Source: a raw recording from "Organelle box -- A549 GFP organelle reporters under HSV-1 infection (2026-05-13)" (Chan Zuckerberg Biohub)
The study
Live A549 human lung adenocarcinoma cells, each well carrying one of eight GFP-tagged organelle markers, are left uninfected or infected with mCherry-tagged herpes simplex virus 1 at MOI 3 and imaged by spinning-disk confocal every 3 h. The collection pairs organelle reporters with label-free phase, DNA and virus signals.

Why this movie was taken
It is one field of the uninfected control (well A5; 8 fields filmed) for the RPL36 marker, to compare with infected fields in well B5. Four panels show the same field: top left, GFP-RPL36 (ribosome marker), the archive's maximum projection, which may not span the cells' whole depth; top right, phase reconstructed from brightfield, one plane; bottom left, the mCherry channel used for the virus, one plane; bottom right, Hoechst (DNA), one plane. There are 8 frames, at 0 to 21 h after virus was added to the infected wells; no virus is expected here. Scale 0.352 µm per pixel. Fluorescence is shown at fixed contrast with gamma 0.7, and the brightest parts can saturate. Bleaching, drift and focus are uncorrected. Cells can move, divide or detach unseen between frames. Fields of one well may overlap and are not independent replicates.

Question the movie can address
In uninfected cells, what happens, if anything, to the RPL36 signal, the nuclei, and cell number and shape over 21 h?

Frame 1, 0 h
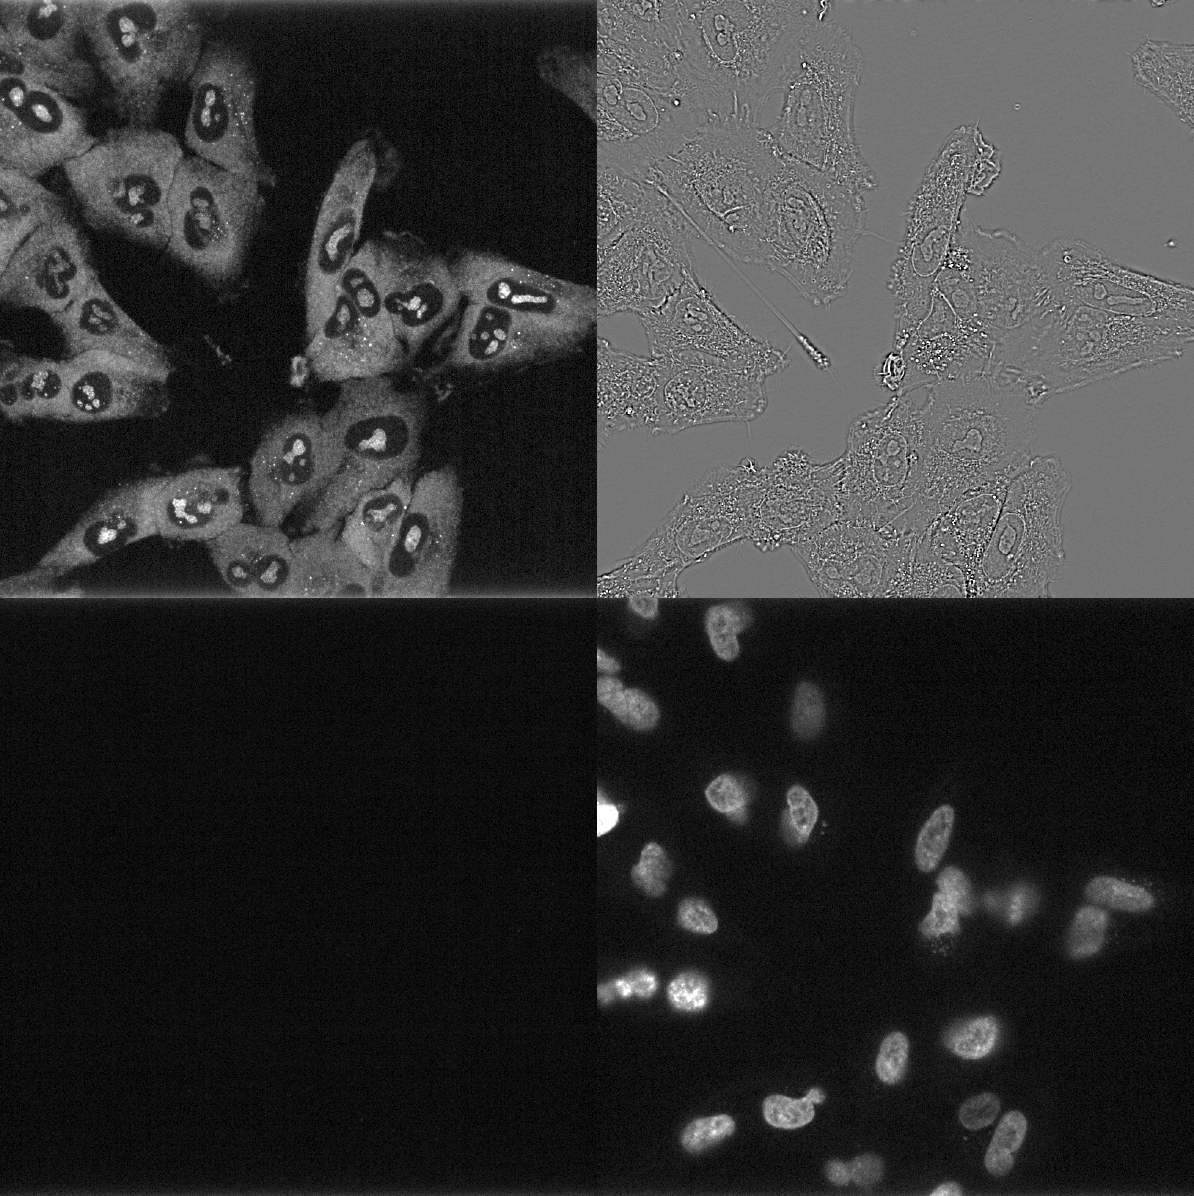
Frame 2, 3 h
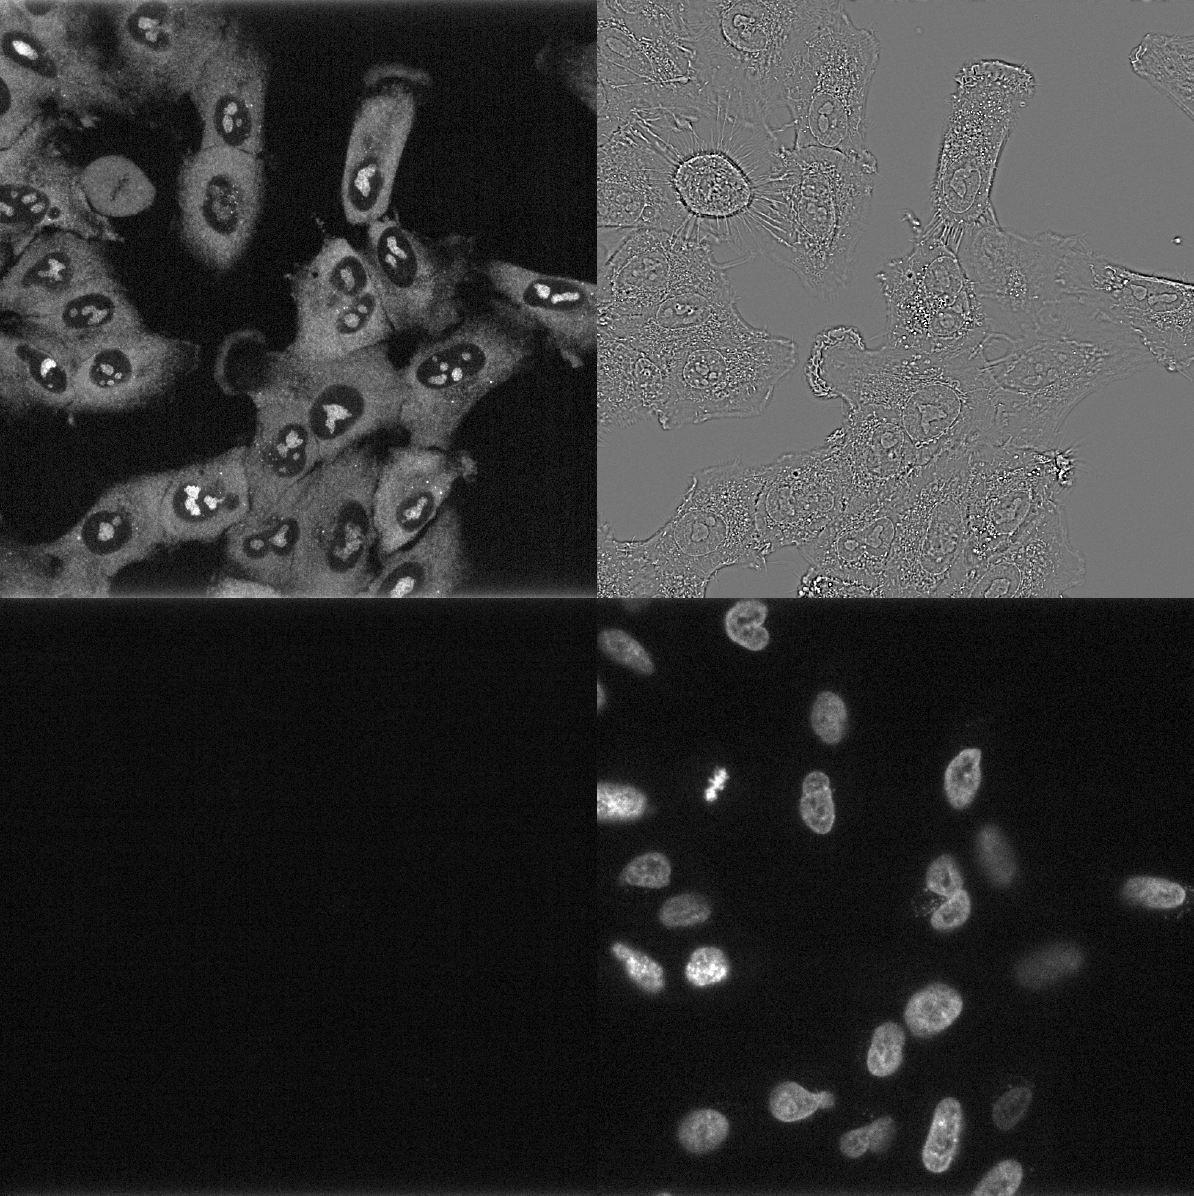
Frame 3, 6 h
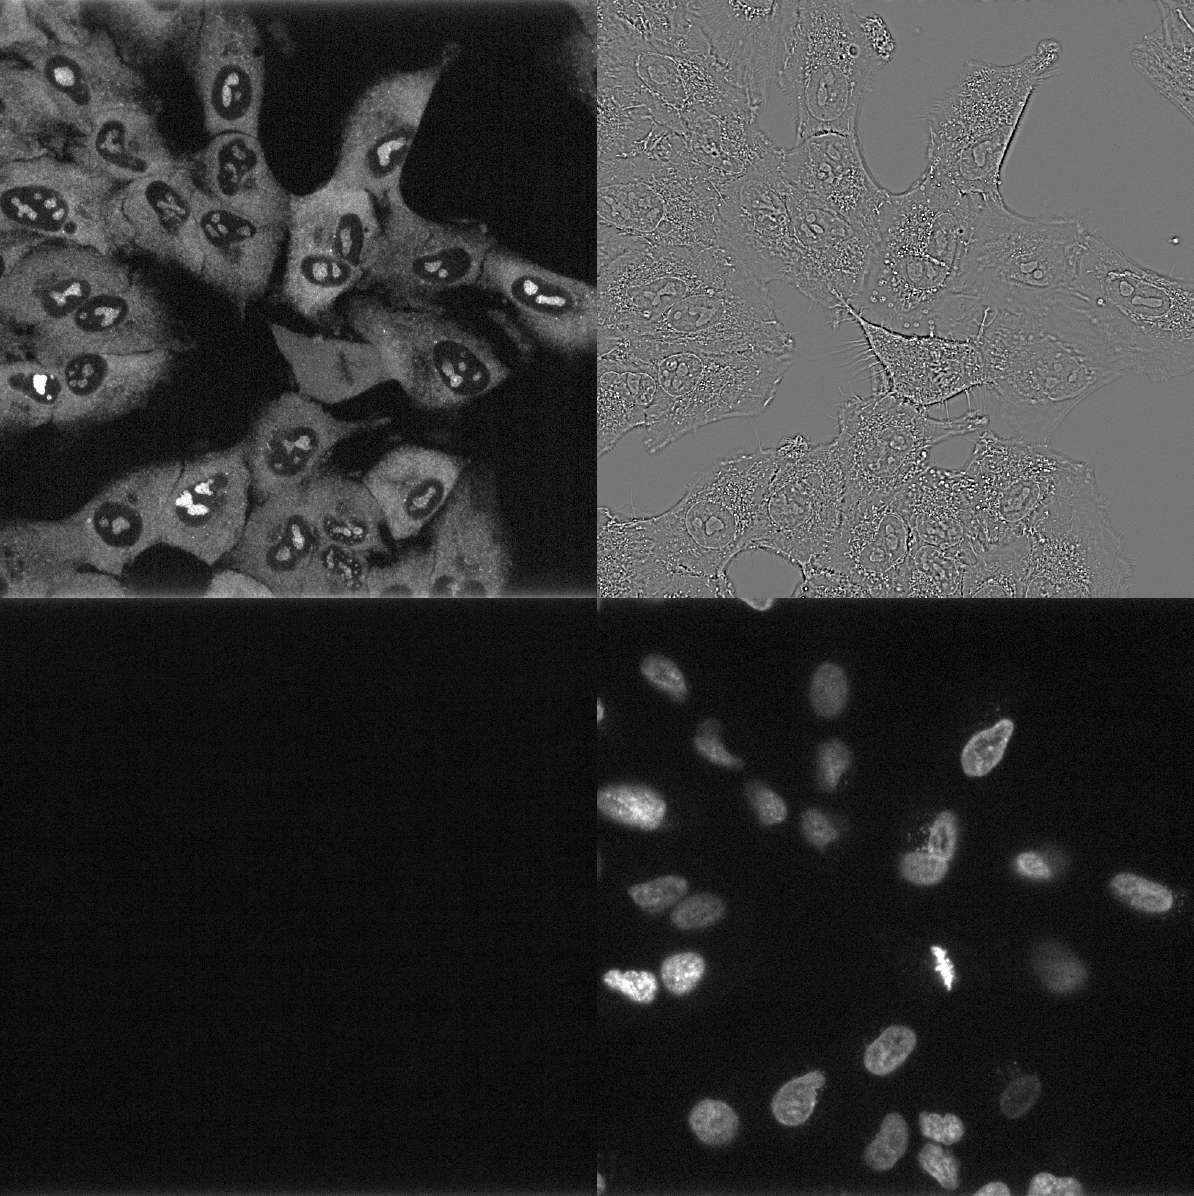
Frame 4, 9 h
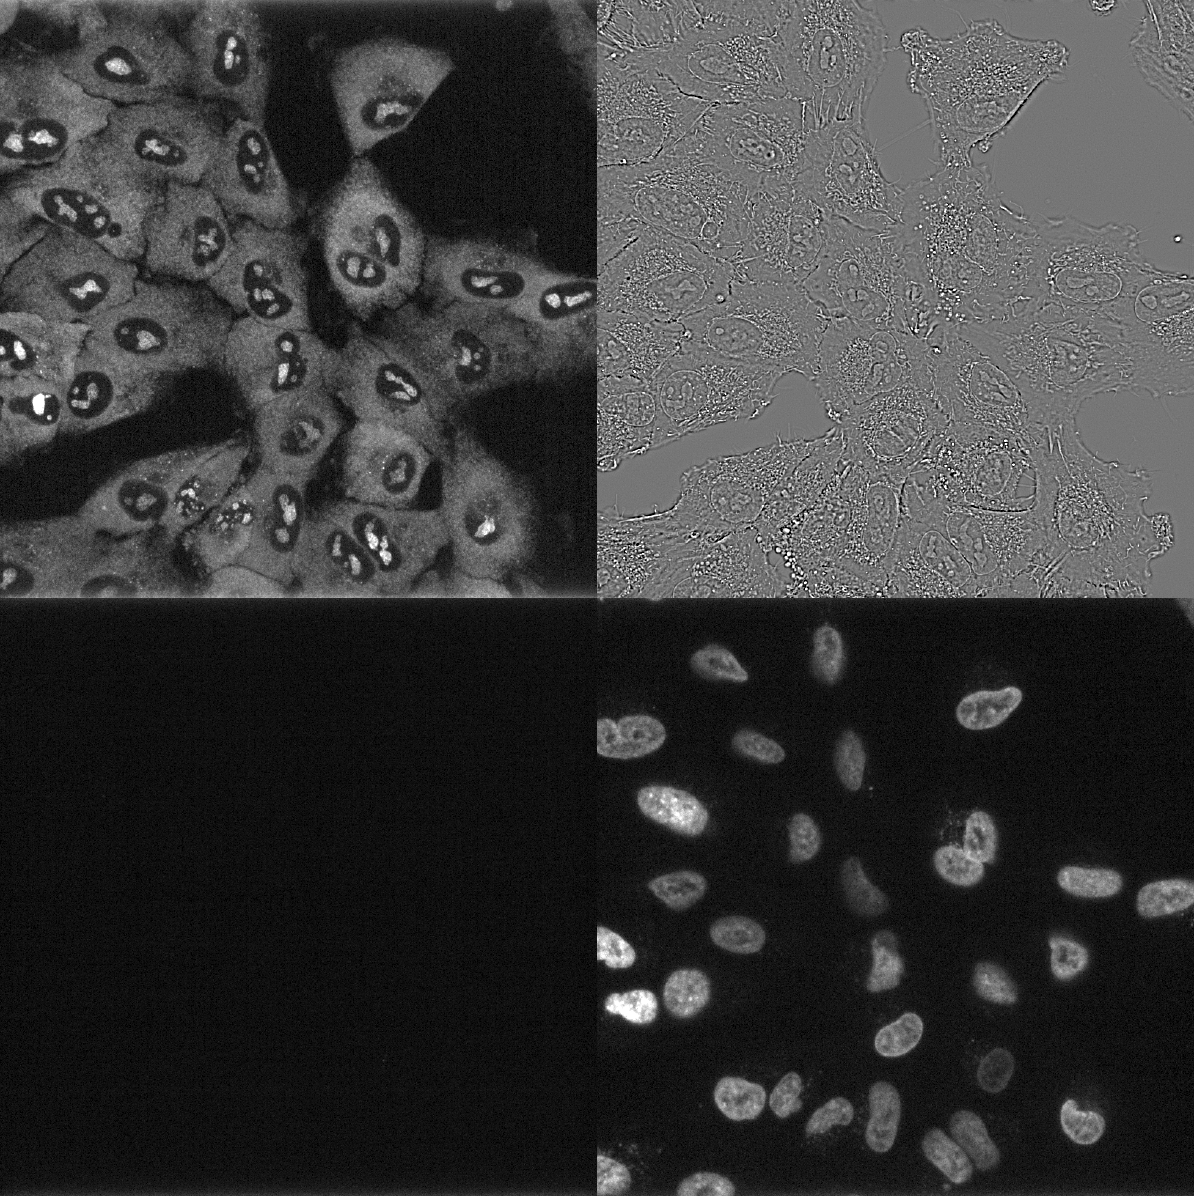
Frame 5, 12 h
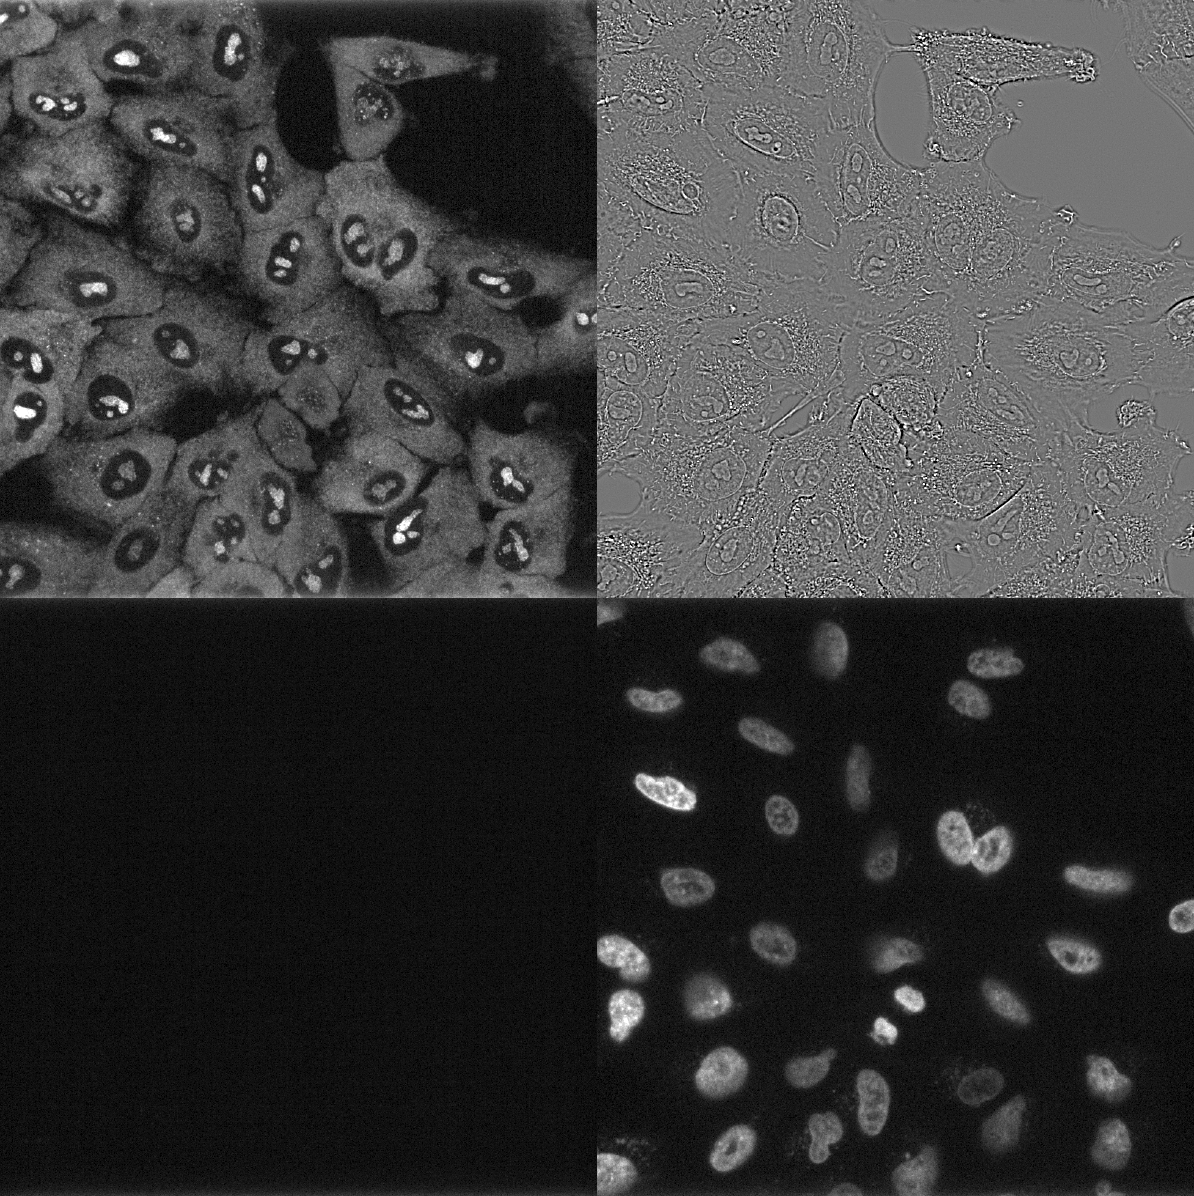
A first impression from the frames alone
A probable binucleate cell enters mitosis and shows two condensed plates, one of them two-lobed. Seen: two touching nuclei stay inside one RPL36 outline to 18 h. At 21 h two narrow bright Hoechst bodies face each other, one curved and one pinched, with diffuse RPL36, no nucleoli and strong blebbing. Established: binucleate cancer cells can divide on bipolar or multipolar spindles. Inference: both chromosome sets may have merged on one spindle and be in late anaphase. Each nucleus might instead have built its own plate, giving two metaphases side by side, or the cell may be dying. The two-plate geometry does not by itself separate these readings.

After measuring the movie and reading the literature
A two-nucleus lung cancer cell splits in two
One uninfected lung cancer cell that held two nuclei for 18 hours was caught in the last picture, at 21 hours, pinching into two bodies with one chromosome mass in each, a known fate of two-nucleus cells.

What could not be tested comes first. Spindle shape, centrosomes and the fate of the daughters cannot be seen, and the Hoechst check proposed by the first reader came out against a simple anaphase. The claim that remains concerns one cell and one frame.

In this uninfected field a cell holds two nuclei within one ribosome-marked outline in 7 of 7 frames to 18 h. All 7 surrounding segmented nuclei link from 18 to 21 h, leaving the pair to become two narrow chromatin masses 15.5 um apart. Nucleoli are gone.

Is the cell dividing, holding two metaphases, or dying? A new test asks whether the cell body is notched on both flanks between the masses. It is (0.40 and 0.21 of the signal beside the masses). So are 4 of 4 ordinary anaphases or telophases (0.12-0.42). None of 6 metaphases, and none of 3 earlier frames of this same cell, is notched on both sides. By eye each lobe blebs, as in one ordinary anaphase, while 6 of 6 metaphases are smooth; polar blebbing in normal anaphase is published. I infer cytokinesis in late anaphase or telophase. My earlier evidence from the dip on the axis is withdrawn: the cell showed a deeper one before dividing.

Other measurements speak against it or leave it open. The masses hold 0.58 of the earlier nuclear Hoechst, like most linked metaphases (0.56-0.67 in 7) and unlike 4 ordinary divisions (0.88-1.31). They differ 1.46-fold, against at most 1.21 in ordinary sisters. The left mass is bent more than any of 12 comparison masses. Their lengths fit metaphase too. Missing chromatin outside the optical plane, including a third set, would explain much of this and is not excluded. So merged chromosome sets, tetraploidy, equality and strict bipolarity are untested.

Could the display have produced it? GFP is a projection, so overlapping neighbours may soften or imitate an edge, but phase, one plane, shows the two bleb-lined lobes too. Hoechst is one plane and cannot give total DNA. Gamma was inverted for all sums, and these masses are unsaturated; many comparison metaphases are saturated. The 3 h interval hides how the division began.

No other dividing binucleate cell was found in 5 movies, and 3 of 3 multinucleate cells followed in sister fields stayed undivided, so no rate follows.

No paper accompanies the record. The nearest opened paper films drug-made binucleate cancer cells, most of which enter mitosis, in two or more ways; bronchial binucleate cells are also filmed dividing. Only the cell line and lack of drug are left as new. The finding is real but ordinary.

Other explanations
1. Multipolar or unequal division, with chromatin out of plane or two sets in the lobed mass (counted as a form of the division above in cell-splitting, but a rival to a two-way, equal split; about 12%). For: low in-plane Hoechst, 1.46-fold inequality, lobed mass. Against: only two cell lobes in the projection. Not excluded, as Hoechst is one plane.
2. Two metaphases side by side, one per nucleus (about 7%). For: Hoechst ratio 0.58 and both lengths fit metaphase. Against: two-sided notches, blebbing lobes, lower compaction (mean 1.5 times the previous nuclei, against about 1.7-2.7 in metaphases). No two-plate metaphase was available as a control.
3. Cell death (about 2%). For: blebbing. Against: one elongated mass per lobe, no fragments, and similar blebbing in an ordinary anaphase. Survival is unseen and caspase untested.
4. Wrong link, or two overlapping cells taken for one (about 1%). Against: 7 of 7 surrounding nuclei linked, common bright cytoplasm over 15-18 h.

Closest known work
PMC3208627 (opened; nearest): live imaging with H2B of cytochalasin-B-induced binucleate cells; 91% of HCT116, 89% of H1299 and 86% of HeLa entered mitosis, with bipolar and multipolar examples. Same event; differs in drug induction, cell lines and a chromatin reporter.
PMC5355243 (opened): live imaging plus FISH of binucleate bronchial epithelial and mesothelial cells, bipolar and tripolar; binucleation also in untreated cells (0.92% HBEC, 7.19% MeT5A). Differs in asbestos and FISH.
PMC11287020 (opened): tracks binucleate cells of several lines into bipolar or multipolar mitosis; the passages read do not mention A549.
PMC13267767 (opened): 158 HCT116 lineages after genome doubling, with bipolar or multipolar first division.
PMC8065111 (opened): control cells bleb mainly at the poles in anaphase.
Left as new: only that the cell is A549 and no drug was given to make it binucleate. No A549 case turned up in searches 18 and 30, which covers titles and abstracts only.

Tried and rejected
On-axis RPL36 dip as a sign of a furrow: rejected, since the same cell shows a deeper dip before division. Hoechst sums as a ploidy test: rejected, because the pair's own sum falls from about 1.16M at 12 h to 0.81M at 18 h through focus or bleaching. Curvature as a sign of anaphase: rejected, since ordinary daughter masses are nearly straight. Phase texture as a bleb score: highest here (0.23), but metaphases (0.12-0.21) overlap other divisions (0.17-0.19). Plate length does not separate the readings. RPL36 cytoplasm falls (333 to 233) but ordinary divisions go either way.

